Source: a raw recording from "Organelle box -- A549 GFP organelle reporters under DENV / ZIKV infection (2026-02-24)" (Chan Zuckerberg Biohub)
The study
Live human lung adenocarcinoma cells (A549), each well carrying one GFP-tagged organelle marker, were imaged in 3D every 6 h in two uninfected wells, a dengue-virus well and a Zika-virus well. The collection allows organelle markers and cell form to be compared across these conditions.

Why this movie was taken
It is one of nine fields filmed with this marker in the Zika well (D4), not chosen for what it shows. Left: GFP-tagged ATG101, a marker for autophagosome formation sites, as a maximum projection that may not span the cells' whole depth. Right: label-free phase of the same field, one plane, reconstructed from brightfield. Both panels are grey; 0.352 µm per pixel. There are only four frames, at 0, 6, 12 and 18 h after the first; filming began a few hours after virus was added, exact delay and dose not given. No channel reports which cells are infected. GFP is shown with fixed contrast and gamma 0.7, and the brightest parts can saturate. Bleaching, drift and focus are uncorrected. Cells can move, divide or detach unseen between frames. Fields of one well may overlap and are not independent replicates.

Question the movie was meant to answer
Do the amount and distribution of the ATG101 signal, and the number and form of the cells, change or stay the same over 18 h in the Zika well?

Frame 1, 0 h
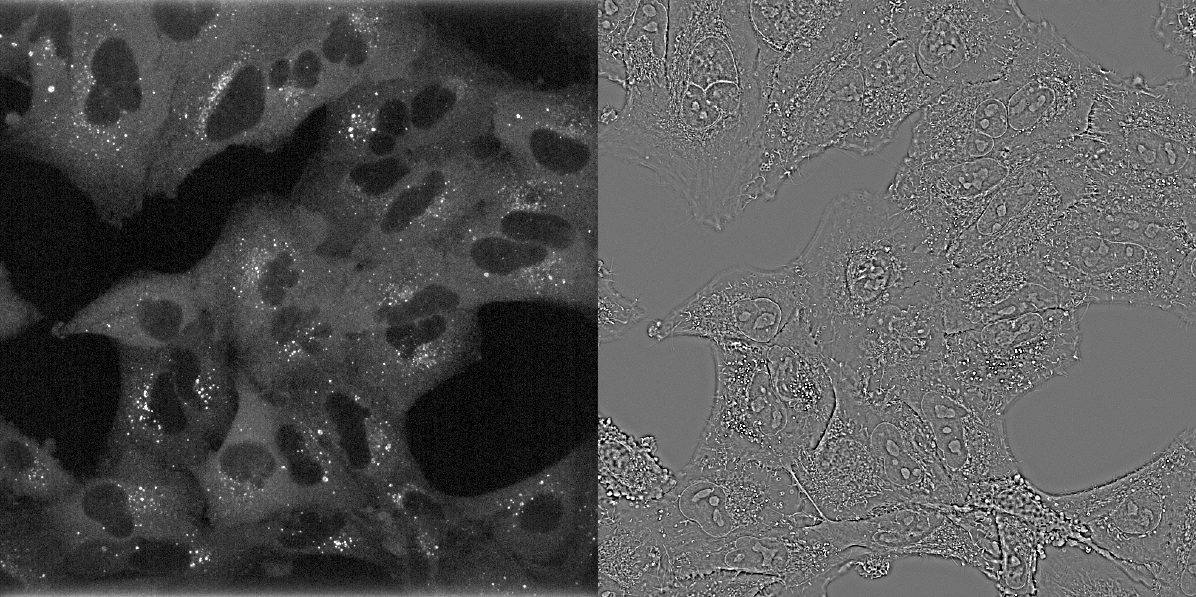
These A549 cells carry GFP-tagged ATG101, a subunit of the ULK1 complex (with ULK1, ATG13 and FIP200) that starts autophagy. In other cells, mTORC1 holds this complex in check when nutrients are plentiful. When that brake lifts, the complex gathers at ER-associated sites, usually for minutes, so frames 6 h apart sample different assemblies rather than follow single ones. Zika virus remodels the ER for replication, and elsewhere its proteins have been reported to alter mTOR signalling and autophagy. The movie asks whether the ATG101 pool or the cells change as infection may proceed.

At the start, most ATG101 is dispersed through the cytosol and largely kept out of the nuclei, which look dark. Most cells also hold bright puncta, clustered beside the nucleus, but numbers vary: one cell has dense groups flanking its nuclear region, while the tapered cell at the patch edge has few. The puncta could be initiation sites, but some may be tag aggregates or lysosomal autofluorescence, and their number does not measure autophagic flux.

The cells are mostly flat, spread and joined into patches around open gaps, with clear nucleoli. A few granular, heaped cells look less healthy. None can be called infected, and this frame is not a pre-infection baseline.

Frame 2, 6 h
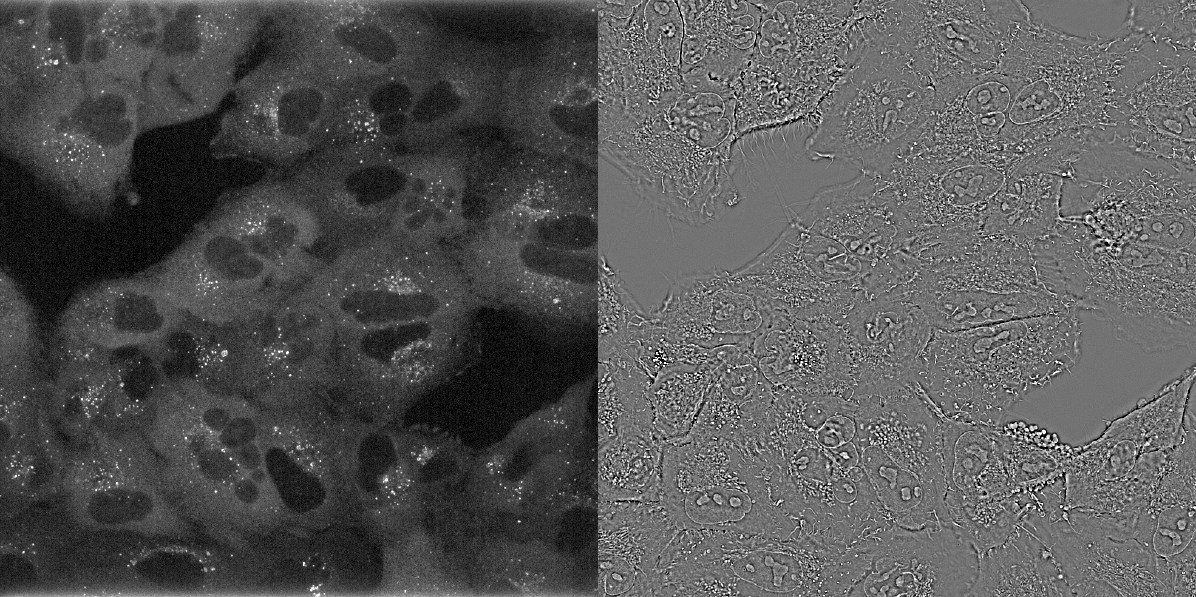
The patch is closing its gaps while its ATG101 pool keeps much the same arrangement. Bare surface has halved, from about 23% to 12% of the field. Cells have spread into the open space below the formerly tapered cell and filled most of it, and that cell, if it is the same one, now has a broad, rounded front. The right-hand gap has also narrowed. Crawling and spreading probably drive this, with division possibly contributing. Elsewhere the upper cell trails fine retraction fibres, so its edge has recently pulled back.

ATG101 is still mostly cytosolic and excluded from nuclei, with puncta clustered beside them. The tapered cell has a few more small puncta, while the coarse clusters flanking the nuclei below it look finer and rearranged. Puncta density over the covered area is nearly level (about 190, then 180 per 10,000 µm²), which argues against a uniform rise in initiation, though turnover between frames is invisible.

The bright lower-central cell held one rounded nucleus with a tiny satellite at 0 h; what is probably the same cell now holds about six separate nuclear profiles. A failed or abnormal division within the 6 h is the likeliest cause, but no mitosis was caught and another cell could have moved in. Lobed or multiple nuclei already existed at 0 h, so this is not evidence of a Zika effect.

The granular heap at the left edge is gone and compact granular cells sit elsewhere; death, detachment or movement could explain this.

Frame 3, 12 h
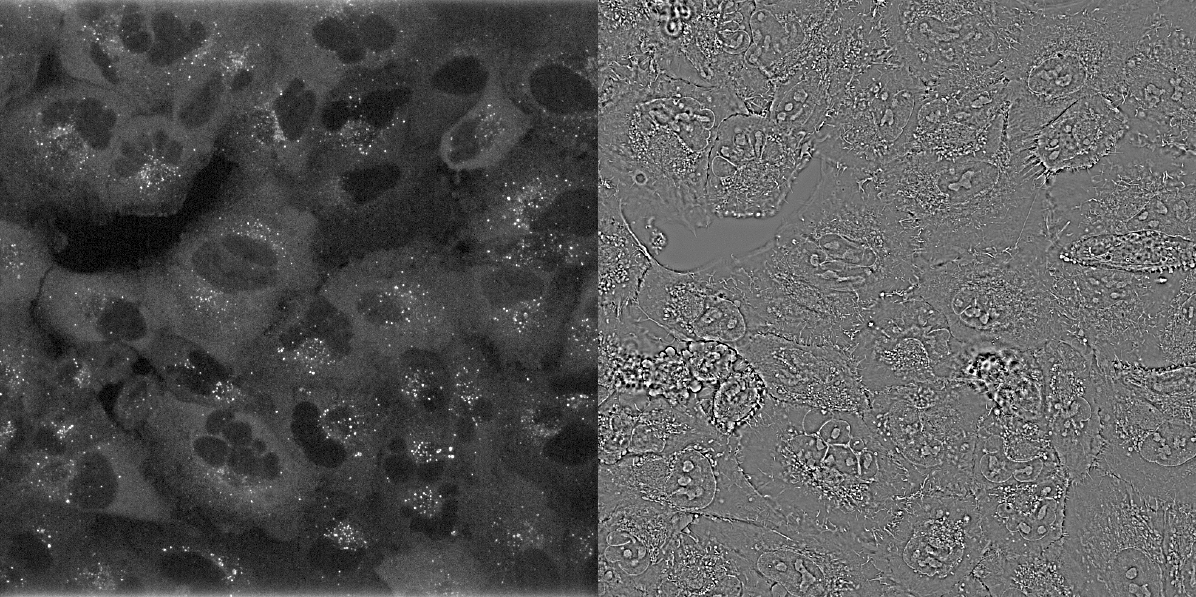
The A549 cells have almost completed their sheet: phase shows cells across the former right-hand gap, and only a narrow remnant of the upper-left gap remains, leaving about 2% of the field bare. Spreading and migration probably account for most of this, though unseen divisions could add cells. They have rearranged so much that the cell with clusters flanking its long nuclei can no longer be matched confidently.

ATG101 remains mainly cytosolic and nucleus-excluded. Its puncta have become more numerous on the right, where cells have covered the gap, but not in the centre, and density over the whole covered area is unchanged at about 190 per 10,000 µm². Newly arrived cells carrying their own puncta explain most of this without more initiation per cell. Neighbours differ in cytosolic signal about as much as before; the dim central area is covered by cells in phase, so it reflects thin or weakly expressing cells. Next to it, a small bright cell with retraction fibres at one end now stands out, probably compact and therefore thicker.

Granular, heaped cells now sit at the left and centre-right, suggesting local stress or death within an otherwise spread sheet. Two small holes, with almost no ATG101 signal, have opened beside the left heap, as if a cell there had contracted. The lower-central cell still has its group of separate nuclear profiles. None of these features identifies Zika infection.

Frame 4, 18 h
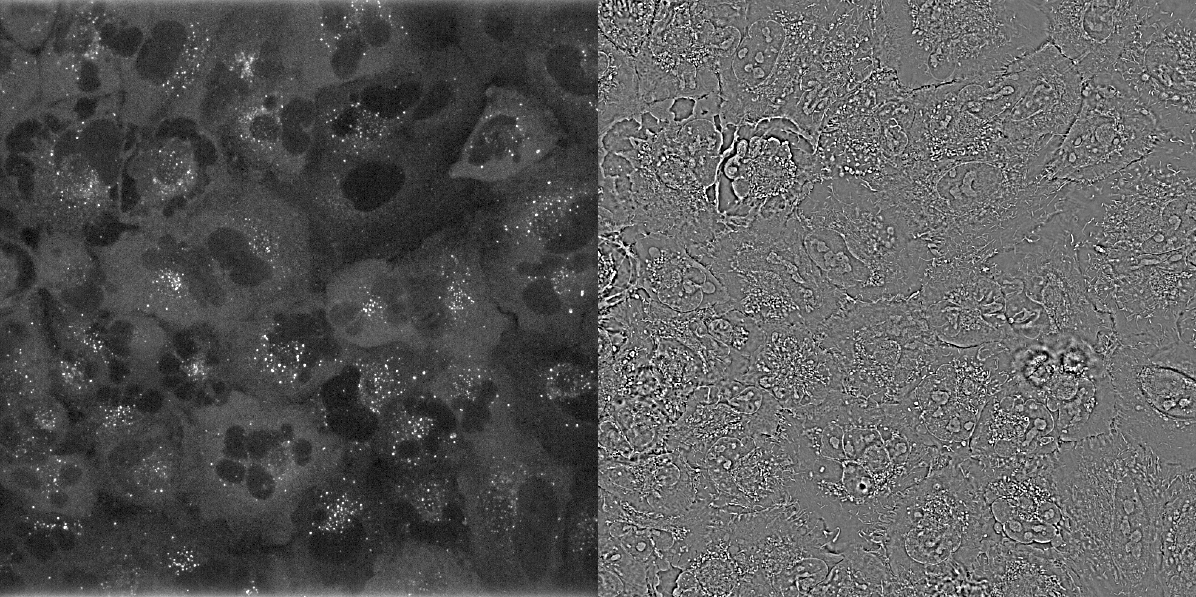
The A549 cells have closed the last large opening, making a nearly continuous sheet. The cell below it, with overlapping nuclei, probably spread forward into the space, and phase confirms cover there. At its upper left, a compact cell now has thick, folded borders with dark pockets around it, and similar pockets edge its left-hand neighbour and a cell at the field margin. The pockets have little ATG101 signal and, in phase, no granules or nucleoli, so they are more likely vacuoles or fluid-filled spaces between cells than nuclear lobes. Zika causes vacuolation in human muscle cells (PMC7508361), but this frame cannot identify it.

ATG101 stays largely cytosolic, with puncta beside nuclei at much the same density, about 200 per 10,000 µm². The spreading cell's cluster looks tighter and brighter, while the small bright cell first seen at upper right at 12 h has hardly changed its puncta number. This favours cell-to-cell variation over a uniform rise in initiation.

Small dark profiles have become commoner, clearly at the left; some are nuclear lobes, others the pockets just described. The left heap has flattened, but a dense granular patch remains there, so its cells need not have detached. The centre-right heap is replaced by two small rounded bodies out of focus, probably on top of the sheet, consistent with dying cells or remnants being shed.

Over 18 h the sheet filled in without widespread loss, and ATG101 shifted only locally. Uninfected wells also largely close their gaps, so closure is no sign of Zika.

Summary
ATG101 is part of the ULK1 complex, which in other cells starts autophagosome formation at ER-associated sites and is restrained by mTORC1 when nutrients are plentiful. Here most of the ATG101 pool stays cytosolic and out of the nuclei from 0 to 18 h, with puncta mainly beside the nuclei. At 0 h the A549 cells form patches around wide gaps covering about 23% of the field. By 6 h they have advanced into these gaps (12% bare), by 12 h the right-hand gap is covered (2%), and by 18 h the sheet is nearly continuous. Spreading and migration probably did most of this; division may have added cells, but none is seen. Puncta change locally: some coarse clusters look finer at 6 h, the newly covered right side carries more puncta at 12 h, and tight juxtanuclear groups stand out at 18 h. Granular heaps come and go, consistent with some death or detachment, though a granular patch remains at the left. One cell probably goes from a single nucleus at 0 h to about six nuclear profiles at 6 h. At 18 h cells at the left have more dark, rounded profiles and folded borders.

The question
The movie answers this partly. Between 0 and 18 h the cells covered the gaps without widespread loss. Cell number remains uncertain because lobed nuclei and unclear borders prevent a reliable count. Cell form changed most at the left by 18 h. ATG101 kept its cytosolic, nucleus-excluded distribution; typical cytosolic brightness and the spread between neighbours stayed much the same. Detected puncta held at about 190, 180, 190 and 200 per 10,000 µm² of covered area, so no uniform rise or fall is evident. Two other fields of the Zika well were also nearly level (about 170 to 180 and 160 to 150), whereas three fields from the two uninfected wells fell (200 to 150, 200 to 110 and 170 to 130). Zika could be sustaining puncta, but this is one infected well, crowding differs between fields, and bleaching and focus are uncorrected, so it is only a lead. Gap closure and multilobed nuclei occur in uninfected wells too. Six-hour gaps hide turnover, so flux is unknown, and no channel shows which cells are infected.

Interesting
1. A lower-central cell shows one rounded nucleus with a tiny satellite at 0 h, then a group of separate nuclear profiles at 6, 12 and 18 h. If it is one cell, which is likely but unproven, it survived with a fragmented nucleus after faulty division. Zika raises abnormal mitoses and micronuclei in neural progenitors (PMC5180086), but multilobed nuclei also occur in the uninfected fields. A DNA and lamin label with frequent imaging, and counts across wells, would test this.

2. Several cells at 18 h gather puncta into one tight cluster beside or between nuclear lobes. These could be initiation sites near the Golgi and centrosome, or lysosomes or tag aggregates; I have low confidence in any one. In A549 cells Zika replication vesicles gather on one side of the nucleus at the microtubule-organizing centre (PMC13288479), so the two could coincide, yet uninfected cells show similar clusters. Co-labelling FIP200, WIPI2, LAMP1, a centrosome marker and double-stranded RNA, with untagged cells as control, would separate them.

3. Dark pockets around the compact upper-left cell at 18 h lack nucleoli and granules, so vacuoles or spaces between cells are likelier than nuclear lobes; a cell partly enclosed by its neighbour could also look like this. Virus-induced vacuolation is possible but unproven. ER, membrane and DNA labels with Zika envelope staining would distinguish these, compared with uninfected wells.

